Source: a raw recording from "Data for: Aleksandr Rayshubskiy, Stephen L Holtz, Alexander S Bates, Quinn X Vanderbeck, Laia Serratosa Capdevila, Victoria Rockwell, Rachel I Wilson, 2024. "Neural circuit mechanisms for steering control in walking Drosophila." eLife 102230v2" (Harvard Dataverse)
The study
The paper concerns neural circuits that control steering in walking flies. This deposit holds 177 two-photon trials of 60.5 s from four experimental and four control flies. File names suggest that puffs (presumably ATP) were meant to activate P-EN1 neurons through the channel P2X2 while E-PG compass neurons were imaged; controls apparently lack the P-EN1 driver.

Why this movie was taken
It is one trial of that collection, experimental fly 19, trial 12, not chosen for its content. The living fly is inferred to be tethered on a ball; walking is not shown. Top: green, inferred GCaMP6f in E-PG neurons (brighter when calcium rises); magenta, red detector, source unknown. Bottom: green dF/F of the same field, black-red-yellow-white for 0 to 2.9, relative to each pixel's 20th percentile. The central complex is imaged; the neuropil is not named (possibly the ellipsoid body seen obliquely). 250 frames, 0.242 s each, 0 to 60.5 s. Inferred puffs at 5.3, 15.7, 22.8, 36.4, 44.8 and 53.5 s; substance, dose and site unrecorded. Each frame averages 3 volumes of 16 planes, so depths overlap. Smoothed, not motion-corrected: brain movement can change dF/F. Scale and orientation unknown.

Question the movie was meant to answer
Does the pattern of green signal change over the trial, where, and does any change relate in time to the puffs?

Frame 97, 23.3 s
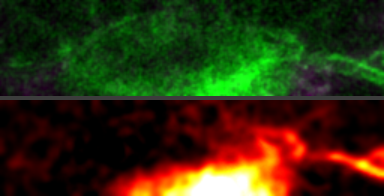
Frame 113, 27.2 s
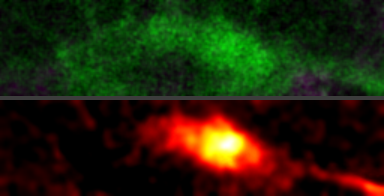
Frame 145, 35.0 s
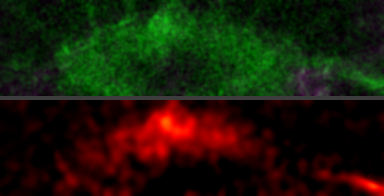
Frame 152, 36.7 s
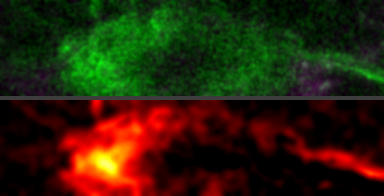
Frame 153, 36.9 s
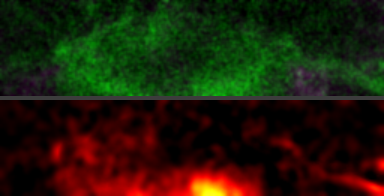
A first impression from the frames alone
E-PG activity converges on one lower-ring site after puffs, whichever side the bump starts from. The E-PG bump starts on the crown and neurite-side shoulder before puff 3 (22.4 s), but opposite the bundle before puffs 4, 5 and 6 (36.7, 44.7, 53.2 s). In each case it becomes intense in the lower ring 0.5 to 1.6 s later (23.3 to 24.1, 36.9 to 37.7, 45.4 to 46.4, 54.4 s). Opposite apparent rotations with a shared endpoint do not fit a fixed angular shift, which is the usual picture of P-EN input. At puff 6 a patch grows nearly in place while the old flank fades. Inference: the puff excites a restricted set of P-EN1 columns, which sets a temporary attractor in the E-PG ring. A fast turn evoked by the puff remains a rival, and lower-ring journeys also occur unprompted but are weaker.

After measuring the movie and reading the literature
Puffs send the compass signal to one spot
In this fly the internal compass signal landed near the same place after 5 of 6 puffs, although only one puff began from the opposite side; the authors report the same tendency, and one control movie also showed weak clustering.

E-PG neurons carry a bump of activity that stands for heading, and PEN1 neurons move it. The first reader said that puffs bring the bump to one lower-ring site from opposite starting sides.

What could not be tested comes first. Walking is not shown, the pipette was never moved in these data, and only four experimental puff movies and one control movie could be scored. The slope test the reader asked for is inconclusive in this movie: five of six puffs start on the same flank (147-215 degrees) and only puff 3 starts on the crown. Without it, landing (0.90) is barely more consistent than shift (0.82), and the leave-one-out slope runs from -0.26 to 1.22. The control is not clean either: 9 of 10 post-puff phases lie within 291-355 degrees, with p from 0.006 to 0.10 depending on the ring centre, though its response is small.

What is seen holds up. Five of six puffs land at 286-311 degrees about a second later, and puff 2 lands at 238. The reader's four puffs (3-6) agree closely (resultant 0.99). The peak rises by 2.6 dF/F against 0.1 at off-puff times, and clustering exceeds off-puff times (p 0.0015-0.03). Lateral movement does not account for it; movement in depth was not correctable. Averaging three volumes per frame could turn a fast sweep into two patches, so I do not claim a jump without a sweep. The cropped lower edge may exaggerate how alike the landings are.

Other experimental movies show a common landing in 3 of 3. One of them, fly 23 trial 7, truly separates the ideas: 4 of 4 puffs, starting on both flanks, end together (slope 0.10, landing 0.95, shift 0.14). Fly 17 lands in one place 3 of 3 times but had little bump beforehand, and fly 23 trial 19 always started on one side, with an amplitude rise that depended on the analysis setting.

The likely cause, a fixed pipette exciting a local set of PEN1 neurons, is not shown by these pixels. It rests mainly on the source, PMC12279373, whose Methods place the pipette near glomerulus 4, report that jumps rarely follow ATP without the PEN1 driver, and say that 'the bump tended to jump to the same location in every trial'. The authors used this to time their puffs. So the finding is real for the puffs counted, its interpretation is partly supported, and it is already in the source paper. Only a landing-versus-start curve over all trials would add to it.

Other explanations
1. Fixed angular shift. Not excluded by this movie without puff 3 (0.90 versus 0.82), nor by fly 23 trial 19; the pairing test found no sign that shift is constant (p 0.38 here, 0.42 in fly 23 trial 7), though n is small. Against: fly 23 trial 7. About 7%. 2. Brain or focus movement. Outlines and the side loop brighten after puffs in flies 19 and 23, and axial movement is uncorrected. Against: survives lateral correction, and fly 17 moves about 1 px or less. About 5% as main cause; probably contributes to apparent size. 3. Puff-evoked turn or arousal, not needing PEN1. Walking unseen and the control shows weak clustering. Against: large amplitude and the paper's control. About 5%. 4. A preferred bump position met by chance. The five shared starts and control clustering allow some of this; amplitude at off-puff times does not match. About 3%.

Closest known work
Nearest, opened: PMC12279373, the source itself; same genotype, manipulation and statement of a common landing site. What is left as new: only a landing-versus-start measurement in a handful of puffs, and that is inconclusive in this movie. PMC10881397 (opened, passages): ATP/P2X2 in the bridge on PFL2 cells, measuring turning. PMC6150698 (opened, passages): connectivity including P-EN1 and E-PG; passages read do not address bump landing. PMC10881393 (word search, no match). PMC9286743 (not opened; abstract only). Green 2017 and 2019 tried by remembered ids, not in the open collection; the source cites Green 2019 for the method and the jump.

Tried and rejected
A check gave NaN in three movies (empty sectors); redone in checks. Angular phase is unreliable in fly 23 because the ring is cropped, so centroid and map correlation are preferred there. Circular-shift null for fly 19 agreed (p 0.004). Fly 19 trial 11 rejected: no image structure. Withdrawn from the first version: 'jump rather than sweep'; calling the control simply negative; reading landing 0.91 versus shift 0.65 as decisive, since one puff carries it. Averaging check: each frame averages 3 volumes and overlaps 16 planes, so a fast sweep can look like two patches and depth can be read as position; but averaging cannot create a puff-locked rise repeated across puffs. The excerpt's cropped lower edge can make different lower positions look more alike.

